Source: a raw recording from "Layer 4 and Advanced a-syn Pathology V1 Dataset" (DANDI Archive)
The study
Alpha-synuclein preformed fibrils, which seed Lewy-like aggregates, were injected into mouse primary visual cortex (V1). Neuronal calcium was then imaged in vivo to follow activity in layer 4 (3-6 months after injection) and, in a different mouse line, at an advanced stage of pathology.

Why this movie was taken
It is one of many runs (visual stimulation or spontaneous, several mice, ages and depths), not chosen for its content. Live Scnn1a-Cre:GCaMP8s mouse 1805, V1, 450 µm deep, 3 months after injection; whether it received fibrils or was a control is not stated. Two-photon imaging of GCaMP8s, targeted mainly to layer 4 excitatory neurons; it brightens when they fire and does not label aggregates. The run is labelled DG, read as drifting gratings; stimulus times are not stored. Left: fluorescence, fixed contrast. Right: dF/F of the same field against each pixel's 30th percentile in this clip, 0% (black) to +79% (white); fine speckle is noise, embossed edges are motion. The clip is 59.6 s from the middle of a longer run, 150 frames 0.4 s apart, each averaging 4 raw frames (10 Hz), rigidly aligned and smoothed; bleaching is uncorrected. Scale not recorded; orientation may be rotated or mirrored.

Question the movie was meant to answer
Which cells in this field, if any, change in fluorescence during the visual stimulation run, when, and are any changes shared between cells?

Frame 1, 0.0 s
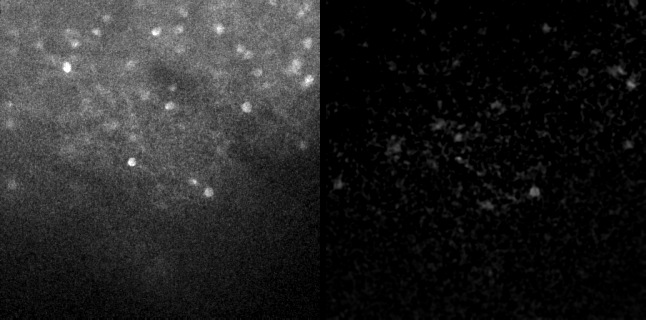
These are excitatory neurons, mainly layer 4, in the visual cortex of a live mouse. They receive thalamic input from the eyes along with dense recurrent and inhibitory input, and pass visual signals on to other layers. When a neuron spikes, calcium enters through voltage-gated channels and binds GCaMP8s, which brightens quickly and fades as calcium is cleared. In other mice, about 90% of layer 4 neurons respond to some drifting grating, but each is tuned to orientation or direction, so any one grating drives only some of them strongly [PMC7092962]. The run asks which cells respond and whether they do so together; fibril seeding might alter this, but this mouse's treatment is unknown and aggregates are unlabelled.

The network is now in a low-activity state. A few dozen somata stand out from hazy neuropil, yet most of the field sits near baseline in dF/F. The larger soma of a close pair at the edge of the well-labelled tissue is modestly raised, as are a few dim somata and neuropil patches, probably from weak or decaying activity. Several of the brightest cells show little dF/F, so their brightness probably reflects strong expression or steadily high calcium. Dark gaps are probably vessels; the dim region beyond the pair may be poorly labelled or poorly illuminated, so silence there means little.

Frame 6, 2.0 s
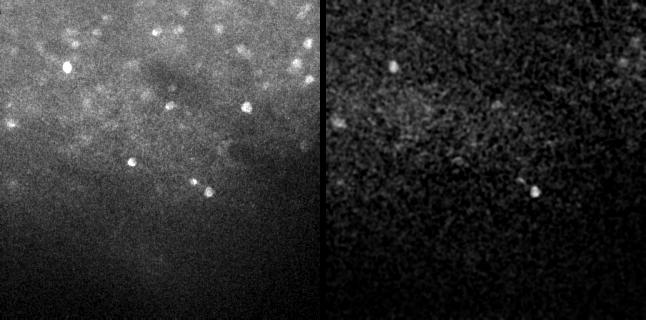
Individual neurons are now firing at different times rather than as one group. The brightest soma, quiet at the start, brightens by 0.4 s, sags, then peaks at 1.2 s and is still partly raised at 2.0 s. This fits two closely spaced bouts of spikes, the second larger, with calcium then being cleared. A soma beside the dark gap and the bright soma nearer the weakly labelled region also rise at 0.4 s, then fade. The larger cell of the pair falls to near baseline by 0.8 s, then climbs to its highest level at 2.0 s, joined by a soma at the field's edge that rises from about 1.2 s.

Different tuning or recurrent input could produce this staggering, but without stimulus times neither can be assigned. The diffuse haze at 0.4 and 2.0 s brightens labelled tissue, vessel gap and weakly labelled region in proportion, while the cells hardly move. Calcium rising together in many axons and dendrites, some out of focus, would do this, though a small change in depth cannot be excluded. Part of the 0.4 s rises belongs to this background. The brightest cell's high resting signal clearly did not mean it was unresponsive.

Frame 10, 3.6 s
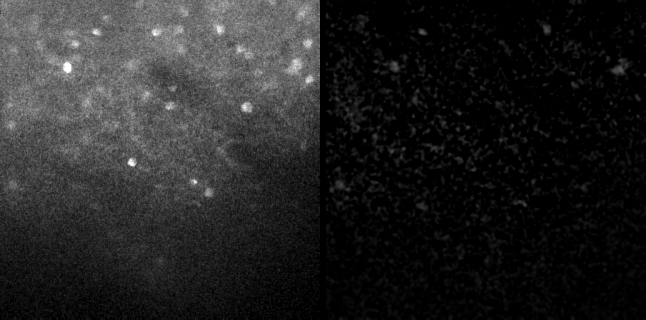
Activity is passing to a different, still sparse set of neurons while the earlier responders recover. The brightest soma fades gradually from its 1.2 s peak and is only slightly raised by 3.6 s, as calcium is cleared, perhaps slowed by a few further spikes. The larger cell of the pair falls steeply by 2.4 s, suggesting a brief burst that stopped, and the field-edge soma beside the well-labelled tissue is back near baseline by 2.8 s.

As these decline, the soma beside the dark gap rises again at 2.8 s and peaks at 3.2 s together with a small soma in the upper tissue and a dim cell near the pair. Shared input or chance could explain this single overlap. Another soma, at the opposite edge, is raised from 2.4 to 2.8 s.

By 3.6 s the neuropil dims across the whole field, and the active somata fall with it. Shared input to the neuropil may have paused, or the focal plane may have changed slightly; nothing here separates the two, but the cells do not visibly shift sideways.

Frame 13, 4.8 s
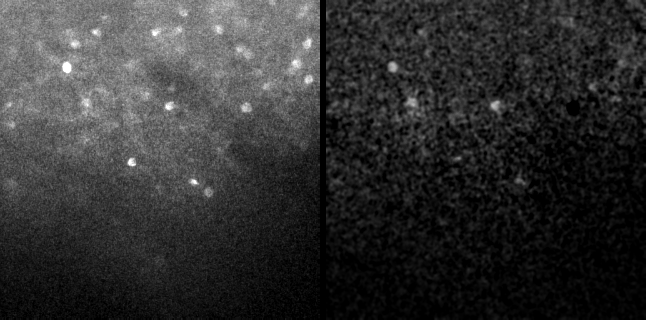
The brightest soma is probably firing again, soon joined by two neurons, so activity stays sparse but partly overlaps. Its dF/F is just above baseline at 4.0 s, when the neuropil is at its dimmest, and rises across the whole soma by 4.4 to 4.8 s. A dim soma in the tissue between it and the weakly labelled region rises faintly at 4.4 s and clearly by 4.8 s, as does a soma beside the central dark gap. All three exceed the local background, so some spiking is likely. A shared input could bring them together, but with different onsets and no stimulus times, chance is as likely.

The neuropil itself recovers by about a fifth between 4.0 and 4.8 s, in every part of the field. Shared activity in many fine processes is a good candidate, since the tissue keeps its shape and position, and it inflates all the somatic rises somewhat. The soma bordering the outer dark gap now looks dark only because it stays at its quiet level while its surroundings brighten, which need not mean inhibition.

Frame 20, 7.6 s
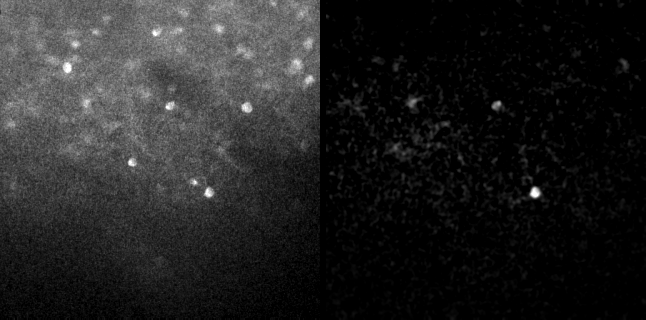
Activity now passes from one member of the close pair to its neighbour, while a third cell fires weakly. The smaller cell rises at 5.2 s, peaks at 5.6 s and is largely recovered by 7.2 s, which fits a brief burst. The soma bordering the outer dark gap, silent until now, is raised at 5.6 to 6.4 s, alongside it. The larger pair cell is only faintly raised at 5.2 s, builds from 6.4 s and stays strongly bright at 7.2 to 7.6 s. Repeated spiking that outpaces calcium clearance would explain this slow ramp. Different tuning or inputs could separate the pair, since proximity need not mean shared drive. The brightest soma meanwhile fades to near baseline by 6.8 s.

The central-gap soma and the dim soma that rose with it at 4.8 s fade and return together at 6.8 s. The dim soma then declines while the central-gap soma peaks at 7.2 s, probably a spike burst, so these two share a second episode. The bright soma near the weakly labelled region simply follows the neuropil, which is also high at 6.4 to 7.2 s and drops by 7.6 s.

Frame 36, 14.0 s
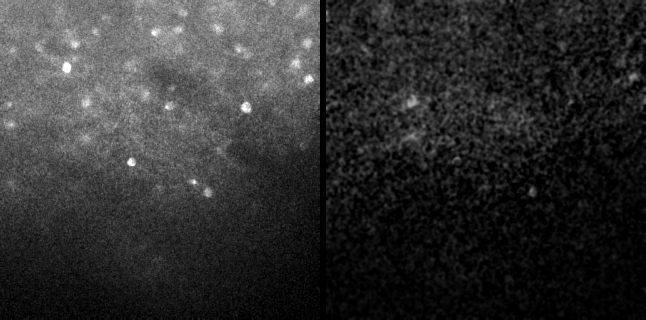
One neuron now fires the strongest burst seen so far, and a few others are active around the same time before the network returns to low activity. The bright soma bordering the outer dark gap rises abruptly at 8.4 s and holds the top of the dF/F scale at 8.8 to 9.2 s, with thin processes lit beside it, probably dendrites in which back-propagating spikes opened calcium channels. The processes have faded by 9.6 s while the soma still looks full. Because the scale tops out, the soma may already be falling, so this does not show that dendrites clear calcium faster. The soma is near baseline by 10.8 s.

A small soma between this cell and the close pair rises and falls with it, and a field-edge soma peaks with it at 8.8 s, so brief shared input is plausible. A second edge soma beside it peaks later, at 10.0 to 10.4 s, when the larger pair cell also shows a second, smaller rise. A weaker rise of the larger pair cell follows at 13.6 s with the first edge soma. By 14.0 s two dim somata rise amid brighter neuropil, one of them well above it.

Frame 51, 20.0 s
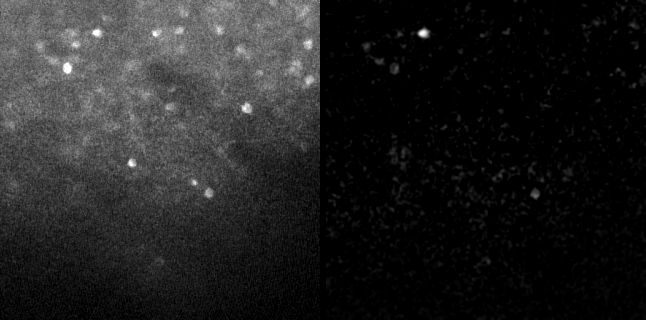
One upper-tissue neuron has entered a long active spell, while most of the network stays quiet. Barely visible at 14.0 s, its soma is bright by 14.8 s, eases at 16.0 s, is near the top of the scale at 16.4 to 17.2 s, eases at 18.0 s, recovers by 18.4 s and remains strong at 20.0 s. Such incomplete recoveries suggest repeated spike bursts, each adding calcium before the last is cleared. A sustained or repeated preferred stimulus could drive this, as could recurrent input.

The close pair is active together at 15.2 s, with the larger cell active since 13.6 s, so the earlier small-to-large handoff was not a fixed sequence. The smaller cell then bursts at 16.0 to 16.4 s, when the gap-border neuron is also raised, as in their overlap around 6 s. A field-edge soma is active nearby in time. Another upper soma flares alone at 18.8 s and fades by 20.0 s.

At 20.0 s the neuropil drops again. Its dips at about 4, 8, 12 and 20 s are spaced in multiples of 4 s, which suggests a stimulus timetable acting on many processes at once more than chance focus changes.

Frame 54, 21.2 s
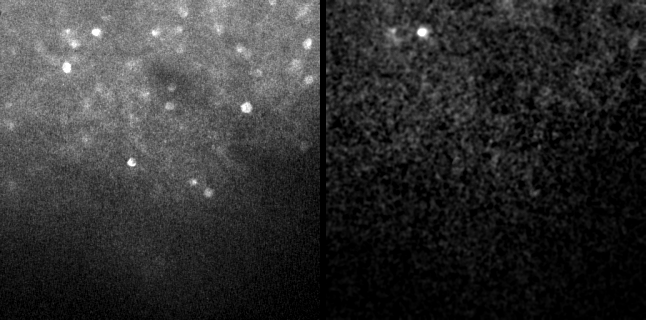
The upper-tissue neuron stays active throughout, extending its long spell while the other somata stay near baseline. Its dF/F weakens at 20.4 s, is still reduced at 20.8 s and returns near the top of the scale at 21.2 s. The neuropil follows the same course, darkest at 20.4 s and hazy across the well-labelled tissue by 21.2 s. Measured against that surrounding neuropil, the soma barely changes, so most of its dip and rebound is shared background and no fresh burst is needed. Steady or repeated spiking still has to keep its calcium high.

Small dim somata beside it brighten at 21.2 s, only a little above the local haze. Weak shared activity is possible, but added background explains much of it.

The brightest soma stays near baseline. The neuropil swing is the largest so far, about a fifth from trough to peak within 0.8 s, and few somata follow it. Many axons and dendrites, including those of cells outside this plane, may therefore share input that does not drive most visible somata strongly. A change of depth or arousal remains possible.

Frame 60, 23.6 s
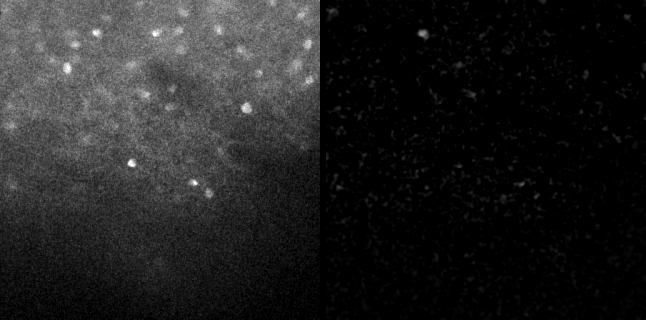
Two neurons fire together in a brief burst while the upper-tissue neuron's long active spell finally winds down. At 21.6 s the soma bordering the outer dark gap brightens strongly, though less than around 8.8 s, and the smaller cell of the close pair rises at the same time, peaking at 22.0 s. The small soma between them is faintly raised at 21.6 to 22.0 s, having also joined the earlier burst. The gap-border and smaller pair cells have now overlapped around 6, 16 and 22 s, which makes shared input more plausible, though a handful of occasions cannot exclude chance.

The gap-border cell is near baseline by 22.8 s, while the smaller pair cell fades more slowly, to weakly raised by 23.6 s, perhaps because it kept spiking a little longer. The upper neuron is already weakening at 23.2 s with the neuropil still bright, so spiking has probably slowed after more than 8 s. The neuropil then dims across the field at 23.6 s, about 4 s after its previous trough began. That background loss exaggerates the neuron's final drop, but it falls more than its surroundings do.

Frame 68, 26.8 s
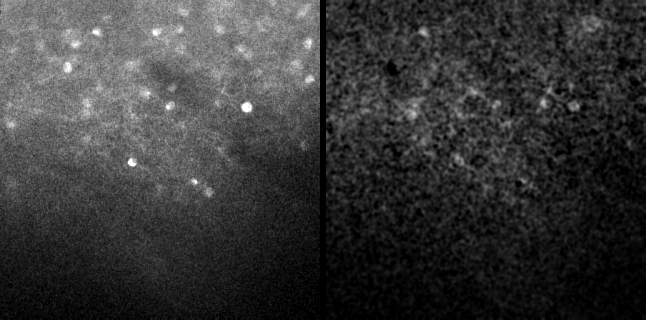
The bright soma bordering the outer dark gap fires another strong burst, its second in about 4 s, after the upper-tissue neuron's long spell ends. That upper neuron is only faintly raised from 24.0 s. The gap-border cell is bright by 24.8 s, near the top of the scale from 25.2 to 26.0 s, weaker at 26.4 s and partly raised at 26.8 s, so spiking probably stopped around 26.0 s and calcium was then cleared. A thin process joins its soma at 25.2 s, probably a dendrite carrying back-propagating spikes, as before.

The smaller pair cell again rises with it, at 25.2 s, but falls sooner. The small soma between them is faintly raised from 24.8 s, and a soma at the opposite field edge also brightens. This repeat strengthens the case for shared input to the gap-border and smaller pair cells, though a common stimulus and a direct connection remain indistinguishable.

At 26.8 s the neuropil surges to its brightest so far, and some dim somata and a fine process rise above it. The brightest soma looks dark there only because it stays at baseline. A brief shared drive to the neuropil fits, with displacement a weaker alternative.

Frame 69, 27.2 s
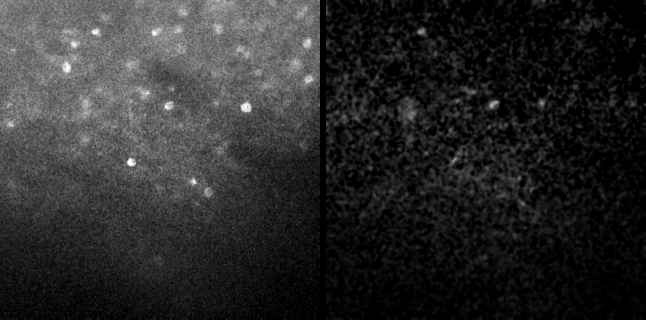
The network shows little clearly new firing here. The gap-border neuron has returned to near baseline, which fits calcium being cleared after its burst stopped. The soma beside the central dark gap is the best candidate for new activity, because it stays raised while the surrounding neuropil darkens and so stands out more. A few spikes could explain this, but its signal is a crescent rather than a filled soma, so a slight displacement may account for part of it.

The neuropil falls by about a tenth within 0.4 s. GCaMP8s can follow a change this fast, and the fall spans labelled tissue and vessel gap in proportion, without any measurable sideways movement. A shared pause in activity across many processes is therefore possible, as is a small change in depth. The brightest soma, which looked dark against the 26.8 s surge, now blends in again because its surroundings have dimmed. A small upper soma and a diffuse patch stay modestly raised, perhaps from weak activity.

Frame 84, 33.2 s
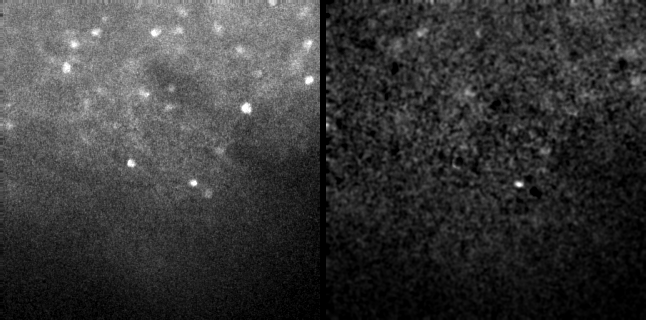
The gap-border neuron fires its third strong burst in about 8 s, and activity then passes through the close pair. Its soma is bright by 28.8 s and at the top of the scale to 30.4 s, with curved processes lit from 28.8 to 30.0 s, probably dendrites invaded by back-propagating spikes. It then declines as calcium is cleared, apart from a small second rise at 32.8 s.

The smaller pair cell does not rise with the main burst, which weakens the case for consistent shared input. Instead the larger pair cell flares from 30.8 s and peaks at 31.2 s, together with the small soma between it and the gap-border cell. The smaller pair cell follows, peaking at 32.4 to 32.8 s, the latter with the gap-border cell's second rise, and is already falling at 33.2 s. A field-edge soma switches on with the gap-border cell at 28.8 s and stays raised to 33.2 s, so its activity spans both episodes. Changing stimuli or recurrent input could explain this order.

The neuropil is dim from 27.6 to 28.4 s, before the burst, and bright at 33.2 s, when inactive somata look dark simply by staying at their baseline.

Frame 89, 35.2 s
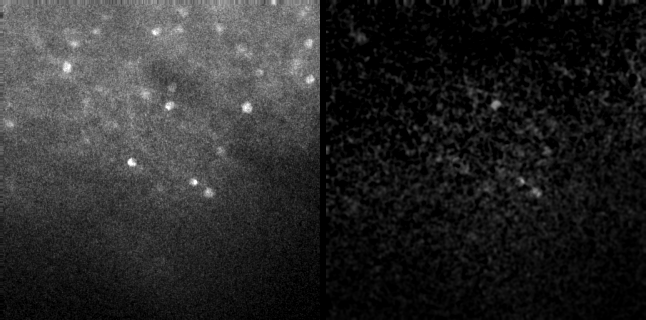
The network falls nearly quiet, then the close pair and the soma beside the central gap become modestly active. The smaller pair cell continues its fall from the 32.4 s peak, from partly raised at 33.2 s to near the background by 34.0 s, which fits calcium clearance after a burst. A dim soma near the central gap stays weakly raised until about 34.0 s, and the upper-tissue neuron is weakly raised over the same time.

At 34.8 s the smaller pair cell brightens again with the small soma toward the gap-border neuron, while the larger cell shows mainly a raised edge. By 35.2 s the larger cell is fuller and its neighbour is fading, which could reflect staggered spiking. The central-gap soma then brightens across its whole body as the upper neuropil darkens, so a few spikes are plausible. The tissue's fine structure matches the rest of the clip least well around 34.4 to 35.2 s, so slight displacement may shape these weak signals. The gap-border neuron shows only a rim at 34.4 s, giving no good evidence of another burst.

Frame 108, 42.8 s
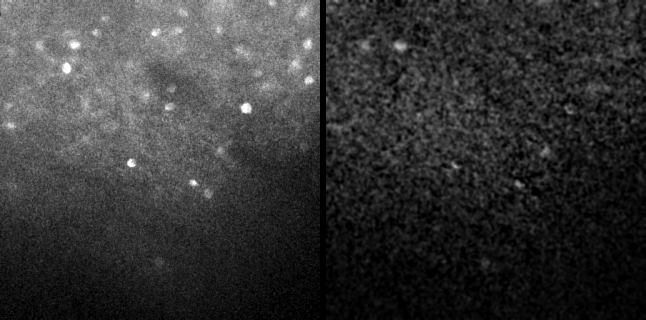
Three neurons are active in turn, ending with another strong gap-border burst. The central-gap soma flares at 35.6 and 36.0 s, filling its whole body while most somata are dark, so a real burst ends its weak earlier rises. The upper-tissue neuron joins at 36.0 s and stays moderately raised to about 38.8 s, a weaker return of its long spell. A dim soma on its side of the tissue is raised over much of that time. The neuropil dips at 36.4 s and again at 39.6 to 40.0 s, continuing the 4 s spacing.

The gap-border neuron then fires its fifth strong burst. It is bright by 40.0 s and at the top of the scale from 40.4 to 41.6 s, with several processes lit until 41.2 s, probably dendrites carrying back-propagating spikes. By 42.8 s only a rim remains. A field-edge soma is raised from 40.4 s, and the small soma toward the pair from 41.2 s. The smaller pair cell, quiet until then, is bright only at 41.6 s, with a lag that argues against strict synchrony but fits looser shared input.

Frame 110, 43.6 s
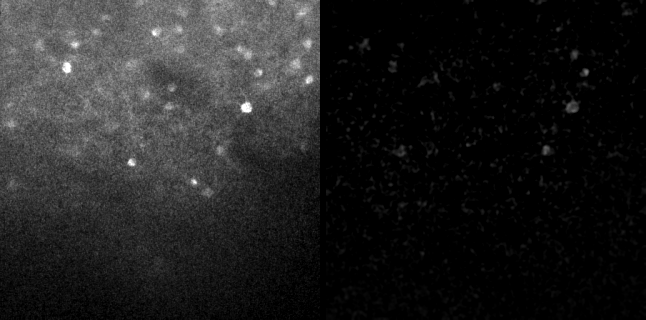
The most convincing activity here is in the small soma between the gap-border neuron and the close pair. It stays raised in all three time points, clearest at 43.2 s, while the surrounding neuropil dims, so a few spikes with slow calcium clearance are plausible. An upper soma raised at 42.8 s is weaker at 43.2 s and nearly lost by 43.6 s. It exceeds the haze at both earlier times, which fits recovery after a brief burst, with the falling background exaggerating it.

By 43.6 s the gap-border neuron is modestly raised across its soma, having shown no clear signal at 43.2 s, and a short process, possibly a dendrite, is visible above it. Two upper somata on the same side stand out with it. Because the neuropil is darker at this moment, added background cannot explain these small rises; a few spikes could, or a slight change in depth. A sixth burst is not established. The neuropil's fall at 43.6 s comes about 4 s after its last trough, so it again fits a shared rhythm.

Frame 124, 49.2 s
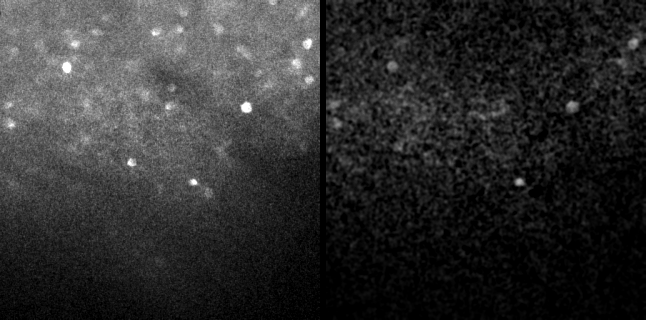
The brightest soma fires its strongest and longest burst so far, and as it recovers the gap-border neuron and the smaller pair cell become active. The brightest soma is modestly raised from 44.4 s and holds the top of the dF/F scale from 45.2 to 47.6 s, through both bright and dim neuropil, so sustained spiking is far likelier than any background change. By 48.4 s it is only modestly raised, so spiking has probably slowed or stopped. A field-edge soma switches on with it at 45.2 s, peaks at 46.0 s and fades sooner; a common input is likely for this pair but unproven. The central-gap soma is weakly raised at 47.6 s.

The gap-border neuron's uncertain rise at 43.6 s came to nothing, being gone by 45.6 s. Its clear sixth strong burst appears at 48.4 to 48.8 s, with short processes lit, probably dendrites. The smaller pair cell rises with it, peaks at 48.8 s and stays bright at 49.2 s while the gap-border soma declines. This recurring association favours shared or linked input over chance, although the main 29 s burst lacked it. The haze at 49.2 s is not clearly new firing in the somata.

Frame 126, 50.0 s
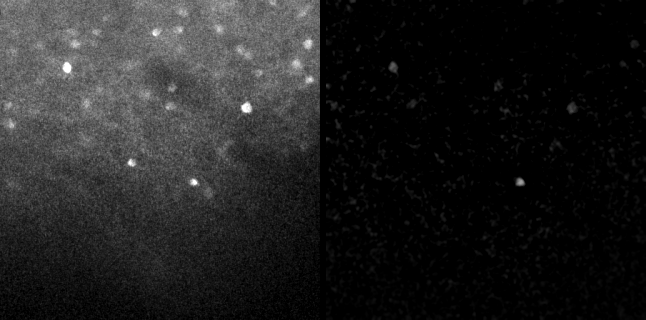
The smaller pair cell is probably still spiking as its associated gap-border neuron winds down. Its soma brightens further from 49.2 s to near saturation at 49.6 s, while the neuropil is little changed, so added calcium from a second spike bout fits better than background. The gap-border neuron shows a small rise at 49.6 s and weakens by 50.0 s, perhaps from a few further spikes. The small soma between them is only slightly raised. This again resembles a loosely linked group whose members fire for different lengths of time, through shared or linked input.

The brightest soma remains modestly raised, perhaps through residual calcium or a few later spikes. The field-edge soma fades throughout.

At 50.0 s the neuropil darkens across the field within 0.4 s, halfway between its usual troughs. The central-gap soma loses its slight rise, and the faint cell inside the gap stands out against a darker background. The tissue otherwise keeps its structure, so a brief pause in shared neuropil activity is as plausible as a focus shift. It exaggerates the simultaneous decline in the active somata, but the smaller pair cell's signal survives it.

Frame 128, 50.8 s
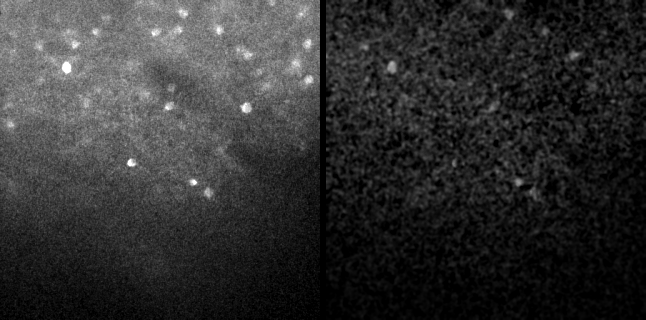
The active group is recovering, with little clear new firing. The smaller pair cell weakens from 50.0 to 50.4 s, and the gap-border neuron is back near baseline by 50.8 s. Both lose signal relative to neuropil that is brightening, so field-wide dimming cannot explain the loss, and calcium clearance after spiking fits.

The brightest soma remains raised across its whole body and is clearly higher than at 50.0 s. Measured against its surroundings it does not rise, so the returning background may account for the increase and added spikes are only possible. A soma in the upper tissue beyond the gap-border neuron is raised at 50.4 and 50.8 s, making it a candidate for weak new activity.

The neuropil has recovered through the whole tissue by 50.8 s, and the faint cell inside the central gap is harder to see against it. The larger pair cell, at or below its usual level for several seconds, rises patchily above the local neuropil by 50.8 s. Weak spiking could explain this, since the tissue shows no measurable sideways movement, but the uneven signal keeps it uncertain.

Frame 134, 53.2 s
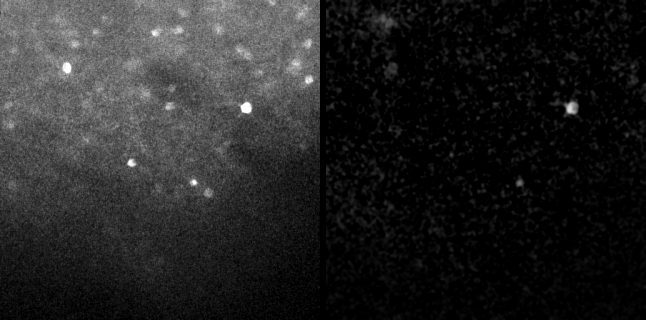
Three neurons fire in a staggered sequence, from the soma beside the central gap to the smaller pair cell and then the gap-border neuron. The central-gap soma builds from 51.2 s, nearly saturates dF/F at 52.0 s, is still bright at 52.4 s and is near baseline by 53.2 s. It fills fully and far exceeds the haze, so a real spike burst is well supported, like its burst at 35.6 to 36.0 s. An upper soma that flared at 18.8 s is also raised at 51.2 s.

As the central-gap cell recovers, the smaller pair cell rises at 52.4 s, peaks at 52.8 s and weakens by 53.2 s. The gap-border neuron flickers at 51.6 s, is raised by 52.8 s and slightly stronger at 53.2 s, with short processes lit, probably dendrites. This seventh clear burst grows while the neuropil darkens, so returning background cannot explain it. The pair cell now leads slightly rather than lags, which fits loosely shared input better than a fixed one-way relay.

The larger pair cell's modest rise at 51.2 to 51.6 s may reflect weak spiking. The brightest soma has largely recovered.

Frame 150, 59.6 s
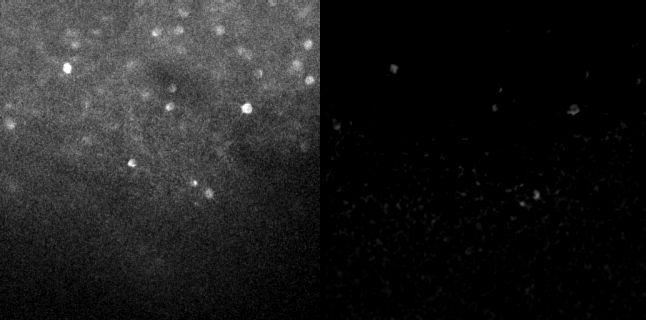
The clip ends with sparse, staggered firing in three neurons rather than one shared event. The brightest soma is strongly raised at 54.0 to 54.4 s and falls by 55.2 s, fitting a brief burst. The larger pair cell is modestly raised with it, as the gap-border neuron recovers.

The gap-border neuron fires again at 56.0 s with a short process lit, its soma filled while the field is dark, so neither haze nor a rim artefact explains this eighth clear burst. It has recovered by 57.6 s, when the larger pair cell flares; that cell peaks at 58.0 s, then declines. The smaller pair cell shows no clear rise in either episode, so its link to the gap-border neuron is recurrent but optional. The brightest soma climbs again from 57.6 s to a strong peak at 58.8 s, probably a second burst, and a soma at the nearby field edge is raised from 57.6 to 59.2 s.

The neuropil is low from 55.6 to 56.8 s and again at 59.6 s, close to its 4 s spacing. Overall, a few cells respond repeatedly with loose overlaps; stimulus drive and any fibril effect cannot be assigned to single cells.

